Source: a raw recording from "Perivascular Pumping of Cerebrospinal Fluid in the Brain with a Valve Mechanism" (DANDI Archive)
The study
The authors image penetrating branches of the middle cerebral artery in living mice by two-photon microscopy, at 0 and 100 µm depth, and puff air on the whiskers to study functional hyperemia, the blood-flow response to neural activity. They ask how arterial wall motion could move cerebrospinal fluid along the spaces around these vessels.

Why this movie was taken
It is one of many recordings under one protocol, not chosen for what it shows, and may be uneventful. Female C57BL/6JRj mouse 313, 87 days old, recording 2, 100 µm plane (depth from the session name; the stock description says 0 µm). FITC dye in the blood makes vessel lumens bright, so their width reports diameter; the vessel wall and surrounding fluid are not labelled. One grayscale panel: the round profile near the centre is the penetrating artery in cross-section, with other vessels around it. Baseline 0 to 30 s, air puffs 30 to 60 s (protocol timing), no stimulus 60 to 89 s. Each of 178 frames averages 57 raw frames (about 0.5 s), so heartbeat pulsation is not resolved. Contrast is fixed; motion and bleaching are uncorrected. Comb-like edges are a scan artefact. No scale is recorded; the picture may be rotated or mirrored.

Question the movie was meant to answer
Does the width of the artery's lumen change during or after whisker stimulation relative to baseline, and if so, when and how?

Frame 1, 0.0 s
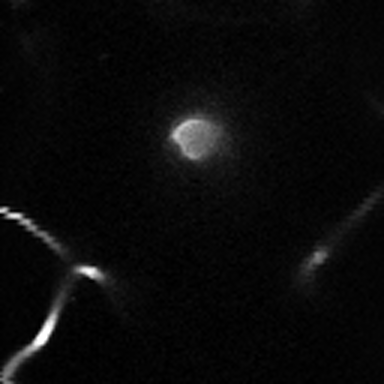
The penetrating artery carries blood from the cortical surface down to the capillary bed, and here, at rest before any air puff, it is open and perfused. FITC in the plasma fills its lumen, which is not a perfect circle: one side comes to a blunt corner with a flattened flank beneath it, perhaps where a branch leaves or where the vessel is cut obliquely. The rim on that side outshines the core, probably because red cells exclude dye and concentrate in the middle of the stream, leaving a plasma-rich layer at the wall. Thin vessels, probably capillaries, fork and dip out of the plane at a distance, leaving the tissue beside the artery largely free of perfused vessels, as is typical around penetrating arterioles.

Unlabelled smooth muscle encircles the lumen and probably holds it partly constricted. In other work, active neurons and interneurons, with endothelial signalling, relax this muscle within seconds, raising local flow; astrocyte calcium rises after dilation has begun and amplifies it when stimulation is sustained [PMC9780254]. The whisker puffs at 30 s test that response. Widening would push the wall outward against the perivascular space, where cerebrospinal fluid lies, but neither is visible here. One frame gives a starting width, not the vessel's tone or its spontaneous variation.

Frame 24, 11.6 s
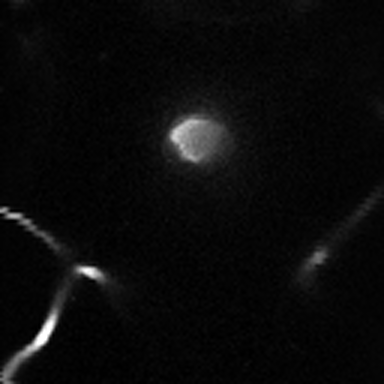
The artery widens at rest, about 20 s before the first scheduled puff, so its smooth muscle has probably relaxed without whisker stimulation. Nearly all of the change comes in the first 4 s and is then largely held. All sides take part: the upper and lower edges separate by about 9% at their widest, near 5 s, while the cornered side and the softer opposite edge also move outward. The mean diameter gains about 8% by 5 s and slips back by only about a percent by 11.6 s. The capillaries move by well under 1% of the arterial diameter, and opposite edges part, which argues against sideways tissue movement; a small focus shift could still contribute.

In other work, cortical arterioles dilate and constrict spontaneously over roughly ten seconds, and locomotion dilates them in awake mice [PMC7556878]. Two other recordings from this mouse also widen in their first 5 s, whereas two from other mice do not, so the start of a scan may rouse this animal. The opening frames sit at a narrow moment, so any puff response should be judged against the later baseline.

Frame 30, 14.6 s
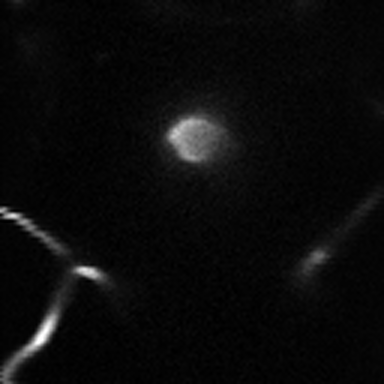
The artery holds the slightly wider state it reached earlier, with no further dilation I can separate from movement, and the puffs are still about 15 s away. Its upper and lower edges stay put throughout. The cornered side sits still until about 14 s, then steps outward in the last half-second, but this is weak evidence of muscle relaxation: the capillary fork and the distant capillary shift slightly the same way and blur at the same moment, while the artery's rim and flank soften too. A change confined to the arterial wall would not do that to separate capillaries, so the brain probably moved briefly, sideways and perhaps in depth, within one averaged frame.

Breathing, posture or a body movement could cause this; the frames cannot say which. If the animal did stir, arousal could dilate the artery over the next few seconds, as reported in awake mice, so the rest of the baseline matters.

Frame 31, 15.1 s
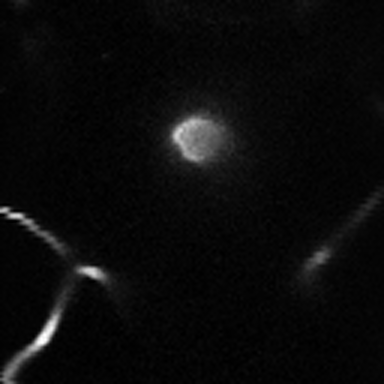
The brain swings back and overshoots its resting place, and the artery's lumen shows no width change I can separate from that movement. Within half a second the capillary fork and the distant capillary both travel from a displacement on one side of their usual position to a similar displacement on the other, each time by two to three percent of the artery's diameter. The artery's cornered side and soft opposite edge go with them. Relaxing or contracting arterial muscle would not carry separate capillaries along, so this reversal strengthens the movement explanation, and it shows the tissue is still moving rather than settled.

The artery's rim sharpens, probably because the vessel moved less during this averaged frame. The cornered side travels further than the capillaries, which may reflect the blur of the previous frame rather than constriction, since the upper and lower edges hold. Any arousal-linked dilation would be expected to develop over the following seconds; none is evident yet.

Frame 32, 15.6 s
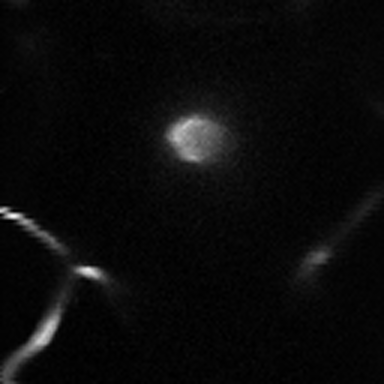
The brain is still moving: having swung to one side at 14.6 s and to the other at 15.1 s, it comes back through its resting place, so the disturbance is a brief to-and-fro rather than two separate shifts. The artery's cornered side spreads outward once more, but the old rim remains visible inside a fainter outer margin. The averaged frame has probably caught the vessel in at least two positions. The capillary fork and the distant capillary return close to their usual positions on average, and the fork's lower limb looks broader and loses about a quarter of its peak brightness, as smearing would make it. The artery's upper and lower edges hold, so its apparent extra width of a few percent, along the direction of movement only, is not good evidence of dilation.

A reversing displacement within about a second suggests a bout of body movement. Steady breathing is a less likely cause, since it should blur every averaged frame much alike. If the animal is awake and stirring, arousal may dilate the artery over the next few seconds, before any puff, so these frames make a poor baseline for width.

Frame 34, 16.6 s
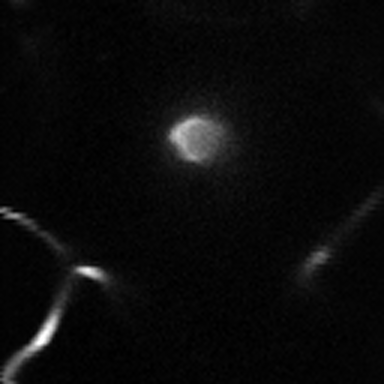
The brain largely settles, and the artery's lumen returns to a single clean outline without a width change I can assign to its muscle. By 16.1 s the doubled rim has merged into one and the capillary fork's lower limb has narrowed and brightened, as expected once the smearing ends. The capillaries still shift slightly from one half-second to the next, by well under the earlier swing. The cornered side ends further inward, but the upper and lower edges hold, so loss of blur explains the narrower look better than constriction.

The fork's upper limb dims over both half-second steps to about two thirds of its usual brightness, while its lower limb stays bright and the distant capillary sharpens. The tissue may have come to rest at a slightly different depth, or denser red-cell traffic may be displacing dyed plasma in that limb. The movement bout has largely subsided, and about a second after the most smeared frame, no arousal-linked dilation is evident.

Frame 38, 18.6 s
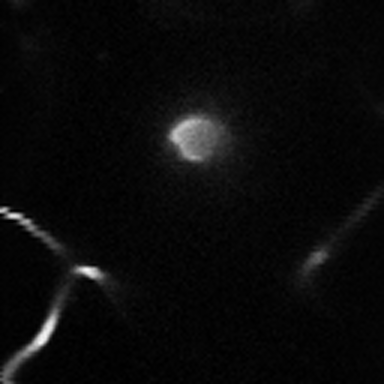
The artery holds its calibre for about 3 s after the smeared frame at 15.6 s, so the dilation that arousal might have caused has not visibly appeared. Its upper and lower edges and mean diameter vary by only about a percent, and the lateral edges show no lasting shift beyond the small residual movements of the tissue.

The fork's upper limb, which had dimmed, recovers over the last second or so, while the distant capillary's bright segment dims slightly. The tissue may be drifting back toward its earlier depth, or fewer red cells, and so more dyed plasma, may be passing through that limb. The two capillaries are separate vessels and change in opposite directions, so a small focus shift is plausible, but neither change bears on the artery's tone. The notch in the artery's flank flickers from frame to frame without a trend, so its shape says little about muscle activity.

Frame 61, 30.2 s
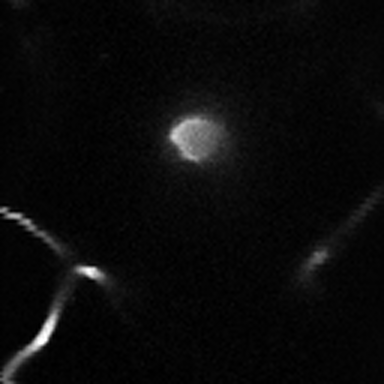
The artery keeps a steady calibre through the last 11 s or so of baseline, so its smooth muscle shows no sustained relaxation or constriction before the puffs. Mean diameter is about 1% smaller than around 18 s and otherwise varies by less than a percent from frame to frame; none of the edges moves outward. Any arousal dilation following the movement bout near 15 s would probably have shown by now, and none has.

The capillary fork and distant capillary stay almost in place, with only slight residual shifts until about 25 s and no further smearing episode. The fork's upper limb fluctuates strongly from one half-second to the next, and is slightly dimmer on average after about 23 s, probably from passing red cells or small focus changes, while the artery does not change with it.

This quiet stretch is a better reference than the opening narrow frames or the disturbed ones near 15 s. Puffs are scheduled to have just begun, but 0.2 s is too early to expect a visible vascular response.

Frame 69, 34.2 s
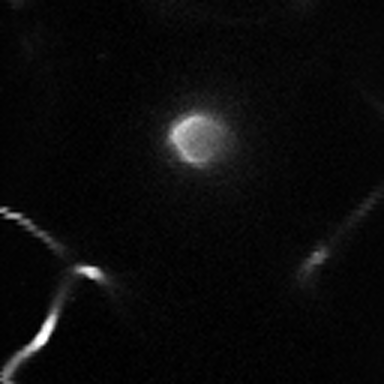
The artery is now dilating, probably because its encircling smooth muscle is relaxing in response to the whisker puffs. For roughly the first 2.5 s after scheduled onset its calibre barely changes. From about 33 s the lumen enlarges steeply, mostly between 33.2 and 34.2 s. The upper and lower edges, which held through the later baseline and its movement bout, now move apart by about 17%, the lower one further. The soft opposite edge spreads too. The cornered side moves outward less, by roughly 3%, so the expansion is uneven. Mean diameter is about 12% above the quiet baseline and is still rising in the last step.

The capillary fork and distant capillary shift by no more than about 2% of the arterial diameter and do not smear. A small tissue or depth shift may therefore accompany the response, but it cannot explain all four sides moving outward. Four other recordings under this protocol, two of them from this mouse, also dilate at about 2 to 4 s after scheduled onset. That shared delay supports a puff-triggered response, though arousal by the puff could contribute.

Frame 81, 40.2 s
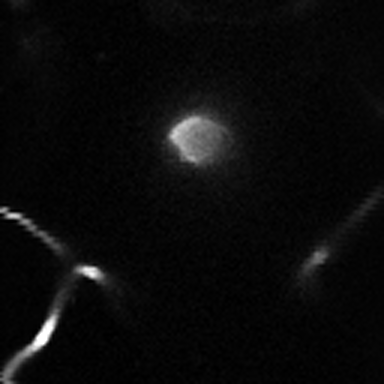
The artery reaches the peak of its first dilation and then narrows gradually, although puffs are scheduled to continue until 60 s. The upper and lower edges are furthest apart at about 34.7 s, some 18% wider than in the quiet baseline, with mean diameter up by about 14%. From about 35.5 s they draw back inward, quickly at first and more slowly after 38 s, without holding a plateau. The soft opposite edge and the cornered side retreat as well. At 40.2 s the lumen is still about 6% wider than baseline, so the muscle has probably regained a little over half of the tone it gave up. Neural drive may be adapting; in awake mice, neuronal calcium peaks early and declines during 30 s of whisker stimulation [PMC9780254].

The capillary fork's upper limb dims abruptly at 35.2 s, to about a quarter of its baseline brightness, near the artery's peak, and recovers unevenly as the artery narrows. Faster or denser red-cell traffic could do this, as could a slight depth shift. The fork's lower limb and junction change little while the artery differs, which favours a real calibre change.

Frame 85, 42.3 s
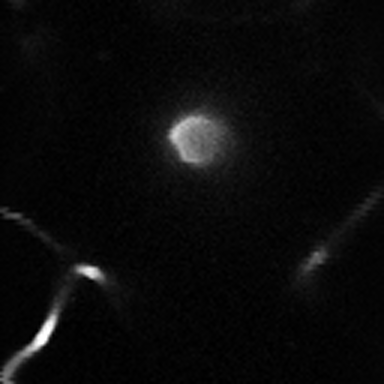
The artery keeps its partly reduced calibre, about 5 to 7% above baseline, until 41.7 s, and then starts to widen again in the last half-second. The upper and lower edges separate by about 5% in that one step, the lower one further, and the soft opposite edge moves outward. Mean diameter rises by about 3%, several times its usual frame-to-frame flicker. The muscle has probably begun to relax again while the puffs are scheduled to continue, although one frame cannot show whether this will last.

The capillary fork's upper limb dims sharply along its whole visible length in the same step, to about a third of its baseline brightness. The fork's junction and lower limb barely change, and the fork hardly moves, though the distant capillary shifts by nearly 2% of the arterial diameter. A dense train of red cells displacing dyed plasma could dim this one limb, and the same limb dimmed near the peak of the first dilation. A small depth shift could also do it, but would not readily part the artery's edges.

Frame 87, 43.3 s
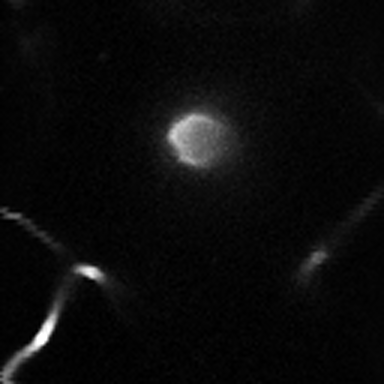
The artery's second dilation continues steeply about 13 s after scheduled puff onset, so its smooth muscle is probably giving up more tone than it did in the first. The upper and lower edges separate over both half-second steps, by about equal amounts, and the soft opposite edge spreads as well. The cornered side also moves outward, by between 2 and 3% of the diameter in this second, much of it beyond the fork's slight movement. Mean diameter gains about 7% and stands about 17% above the quiet baseline, already larger than the first peak.

The fork's upper limb stays dim, brightening a little and then dimming again while the lumen widens steadily, so the two do not follow each other from frame to frame and a simple depth shift explains the widening poorly. Continuing puffs could drive this second rise, but spontaneous vasomotion or arousal remains possible. One second cannot show whether it will last.

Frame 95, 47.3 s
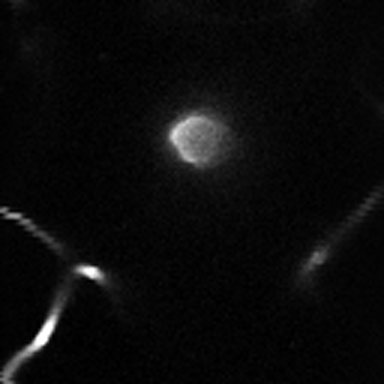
The artery reaches the largest calibre of the recording so far at about 43.8 s, some 18% wider on average and 21% between its upper and lower edges than in the quiet baseline. It stays near that size until about 45.3 s and then narrows. By 47.3 s mean diameter is about 11% above baseline, so the loss from the peak is six to seven percent, well beyond frame-to-frame flicker. The upper and lower edges, the cornered side and the soft opposite edge all draw inward while the capillary fork hardly moves. The smooth muscle has probably regained some tone while puffs are scheduled to continue.

The fork's upper limb, dim throughout the peak, brightens unevenly as the artery narrows. That pairing could reflect red-cell traffic following arterial calibre, since it recurs with this second rise, but a small depth shift that accompanies dilation would look similar.

Two rises, with partial narrowing between them, during one scheduled puff train suggest fluctuating tone rather than a steady plateau. Spontaneous vasomotion or bouts of arousal superimposed on the evoked response could produce this; one trial cannot separate them.

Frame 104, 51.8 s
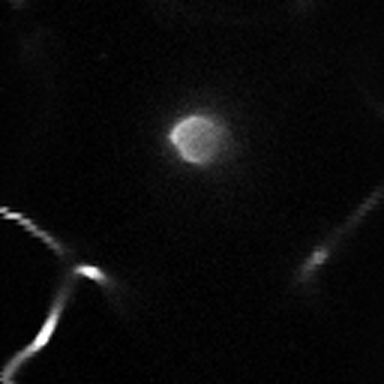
The artery goes on narrowing through this interval, so its smooth muscle is probably still regaining tone although puffs are scheduled to continue. Mean diameter falls from about 11% to between 5 and 6% above the quiet baseline, quickly until about 48.3 s and then more slowly. All sides draw inward: the upper and lower edges by a similar amount, the cornered side and the soft opposite edge less. The change is gradual, with no single step, but its total is several times the frame-to-frame flicker. The lumen has not returned to baseline and is close to the size it had between the first two dilations.

The capillary fork stays in place without smearing, which argues against another movement bout. Its upper limb dims briefly near 50 s and is then brighter by 51 s than at any time since the second dilation began, while the lower limb and junction change far less. The limb again brightens as the artery narrows, through varying red-cell traffic or a small focus change.

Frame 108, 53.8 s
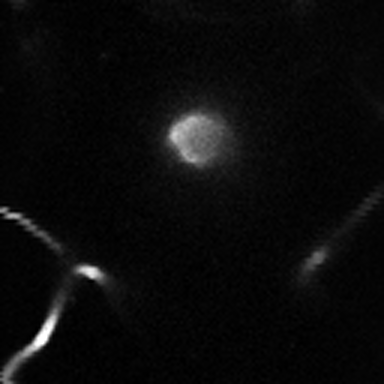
The artery is beginning a third dilation about 23 to 24 s after scheduled puff onset, so its smooth muscle is probably relaxing again. Narrowing first continues to about 52.3 s, where mean diameter is still 4% above the quiet baseline. From 52.8 s the upper and lower edges move apart, most clearly in the last half-second, by about 8% in all, and mean diameter gains about 7%. The cornered side and the soft opposite edge also move outward.

The fork's upper limb dims as the lumen grows, for the third time, and the distant capillary shifts by up to about 2% of the arterial diameter, so a small depth change may exaggerate the gain. The fork's lower limb and junction stay sharp and almost in place, however, which argues against a movement bout as the main cause. Rises beginning roughly 10 s apart fit slow vasomotion superimposed on the evoked response, but continuing puffs or arousal could also drive this one, and it is too recent to show whether it will last.

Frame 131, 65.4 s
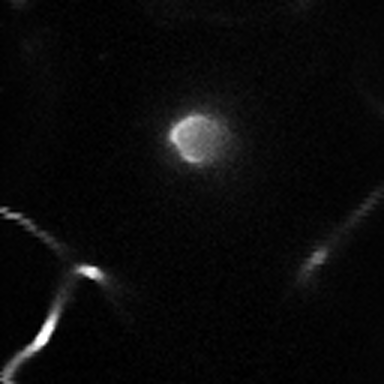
The artery's third dilation peaks at about 54.3 to 55.3 s and then partly reverses, leaving the vessel clearly wider than baseline 5 s after puffs are scheduled to stop. At the peak, mean diameter is about 15% above the quiet baseline and the upper and lower edges are about 19% further apart. The smooth muscle regains some tone between 55.5 and 59 s, while puffs are still scheduled, and mean diameter falls to about 9% above baseline. It then holds at 8 to 10% until 65.4 s, with no distinct narrowing when the puffs finish.

The capillary fork stays in place, and its upper limb remains dimmer than in baseline throughout, at roughly two thirds to three quarters of its earlier brightness on average. The artery's persistent width and the dim limb together fit continued raised flow, though a slight lasting depth shift could contribute to both.

The fall before puff offset cannot be caused by withdrawal of the stimulus. Adapting neural drive or fading vasomotion are likelier, and the sustained width afterwards suggests that dilators clear slowly or that arousal persists.

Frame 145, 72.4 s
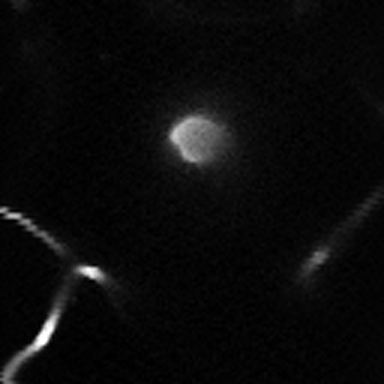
The artery narrows slowly through this interval, so its smooth muscle is probably still recovering tone after the puffs. Mean diameter falls from about 9% to between 3 and 4% above the quiet baseline over 7 s. The upper and lower edges draw inward by about 6%, the cornered side retreats and the soft opposite edge moves in a little. No single step stands out, but the total is several times the frame-to-frame flicker. The capillary fork shifts by well under 1% of the arterial diameter, and its upper limb brightens unevenly toward its baseline level as the artery narrows, as it did after the earlier peaks.

No fourth dilation has appeared. The earlier rises began about 10 s apart during the scheduled puffs, so a regular rhythm independent of stimulation should probably have produced another by now. Its absence modestly favours the puffs having supported those rises, but spontaneous vasomotion is irregular, and one recovering stretch cannot exclude it.

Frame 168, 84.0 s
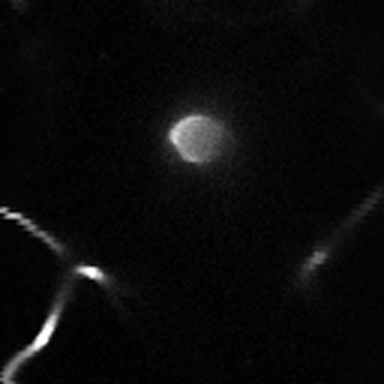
The artery's recovery has levelled off: to 84 s, about 24 s after puffs are scheduled to stop, mean diameter stays mostly 4 to 6% above the quiet baseline. Its smooth muscle has probably settled at slightly lower tone than before the puffs. There is a shallow dip near 81 s, followed by re-widening of about 3% by 82.5 s, when the cornered side and upper edge move outward. That is a small fluctuation in tone or focus rather than a dilation like those during the puffs. A brief ripple in the unlabelled background near 73 to 75 s is electronic noise and does not affect the vessel. The capillary fork keeps its position, and its upper limb, now near its baseline brightness, dims only briefly near 76 to 77 s, probably through passing red cells or a small focus change.

Nearly 19 s have now passed without another large rise, whereas three began within about 20 s during scheduled puffs. The later baseline was similarly quiet. This strengthens the case that puffs, directly through neural activity or through arousal, supported them, though one trial cannot exclude irregular spontaneous vasomotion.

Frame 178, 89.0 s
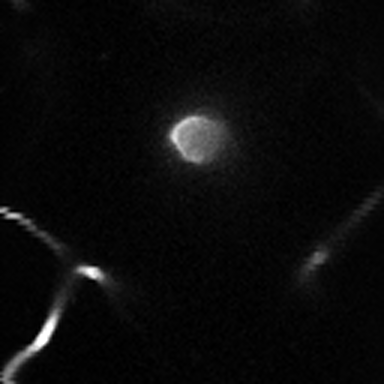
The artery ends the recording about 5% wider than in the quiet baseline, with no further recovery over the last 5 s, so its smooth muscle has probably kept slightly reduced tone to 29 s after puffs are scheduled to stop. The upper and lower edges and the cornered side move little more than the frame-to-frame flicker. The capillary fork's upper limb dims briefly at 85 and 87 s and slightly at the end, probably from passing red cells or small focus changes, while its junction and lower limb stay bright and in place. Because the capillaries have drifted by about 1% of the arterial diameter, a slow depth change could account for part of the residual width.

Across this trial, the lumen first widened about 3 s after scheduled puff onset, reaching about 14% above baseline in mean diameter. It partly narrowed, rose to about 18% and then about 15%, began falling before the puffs ended and recovered slowly and incompletely. That fits functional hyperemia with fluctuating tone. The 8% widening early in baseline, however, shows that this artery also dilates without puffs, so one trial cannot separate neural drive from arousal or vasomotion.

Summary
The penetrating artery feeds the cortex from the surface, and its encircling smooth muscle sets its calibre. FITC-filled plasma shows the lumen; the muscle is unlabelled, so changes in tone are inferred. The artery was narrowest at 0 s and widened by about 8% in mean diameter within the first 5 s at rest. A brief to-and-fro tissue movement near 15 s smeared artery and capillaries together, without clear dilation, and calibre was then steady within about 1% until 30 s.

About 3 s after scheduled puff onset the artery dilated, peaking near 35 s at about 14% above the quiet baseline. It narrowed to 5 to 6% above by 41 s, dilated to about 18% at 44 s, fell to about 4% by 52 s and dilated to about 15% at 54 to 55 s. It had dropped to 9% by 59 s, before the puffs were due to stop, held there until about 65 s, drifted down to about 5% by 73 s and ended near that level.

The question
Yes, the lumen changes. Relative to the quiet baseline (about 19 to 30 s) it widened in three waves during the scheduled puffs, by about 14, 18 and 15% in mean diameter and by 18 to 21% between the upper and lower edges, and never fully returned to baseline between them. After the puffs it recovered slowly and incompletely, with no undershoot; a slow focus drift may account for part of the final 5%. Frame-to-frame flicker is under 1%, and all four sides move outward while the capillaries shift by only about 3% of the arterial diameter or less, so focus alone is an unlikely explanation. Four other recordings under this protocol, two from this mouse, also began to dilate about 2 to 4 s after 30 s, which supports a puff-triggered first response. Their later rises came at different times or not at all. Cause is therefore less certain for the second and third waves, and the resting dilation before 5 s shows that this artery also dilates without puffs.

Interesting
1. The artery expands unevenly: the cornered side moves outward roughly half as far as the other sides. A branch origin or local tethering could restrain it, making displacement of surrounding fluid uneven too. I am fairly confident of the asymmetry, but not its cause; an oblique cut could mimic it. Fast z-stacks with labelled smooth muscle and perivascular fluid would test this.

2. Three rises began roughly 10 s apart during the scheduled puffs, with no comparable one in the following 29 s. In other work on awake mice, 30 s of whisker puffs gave an early peak and a later, larger phase that depends partly on astrocyte calcium [PMC9780254]; separate waves differ from that averaged course. Vasomotion or bouts of arousal could add them. Confidence is low to moderate. Many repeats with varied puff durations, sham puffs and pupil and movement tracking would test it.

3. The capillary fork's upper limb dims during each dilation, to about half its baseline brightness during the largest, and recovers as the artery narrows, while its junction and lower limb change far less. Denser or rerouted red-cell traffic during raised flow could do this, but so could a small depth shift accompanying dilation; confidence in the association is moderate and in the cause low. Fast line scans along both limbs, with a depth reference, would separate these.

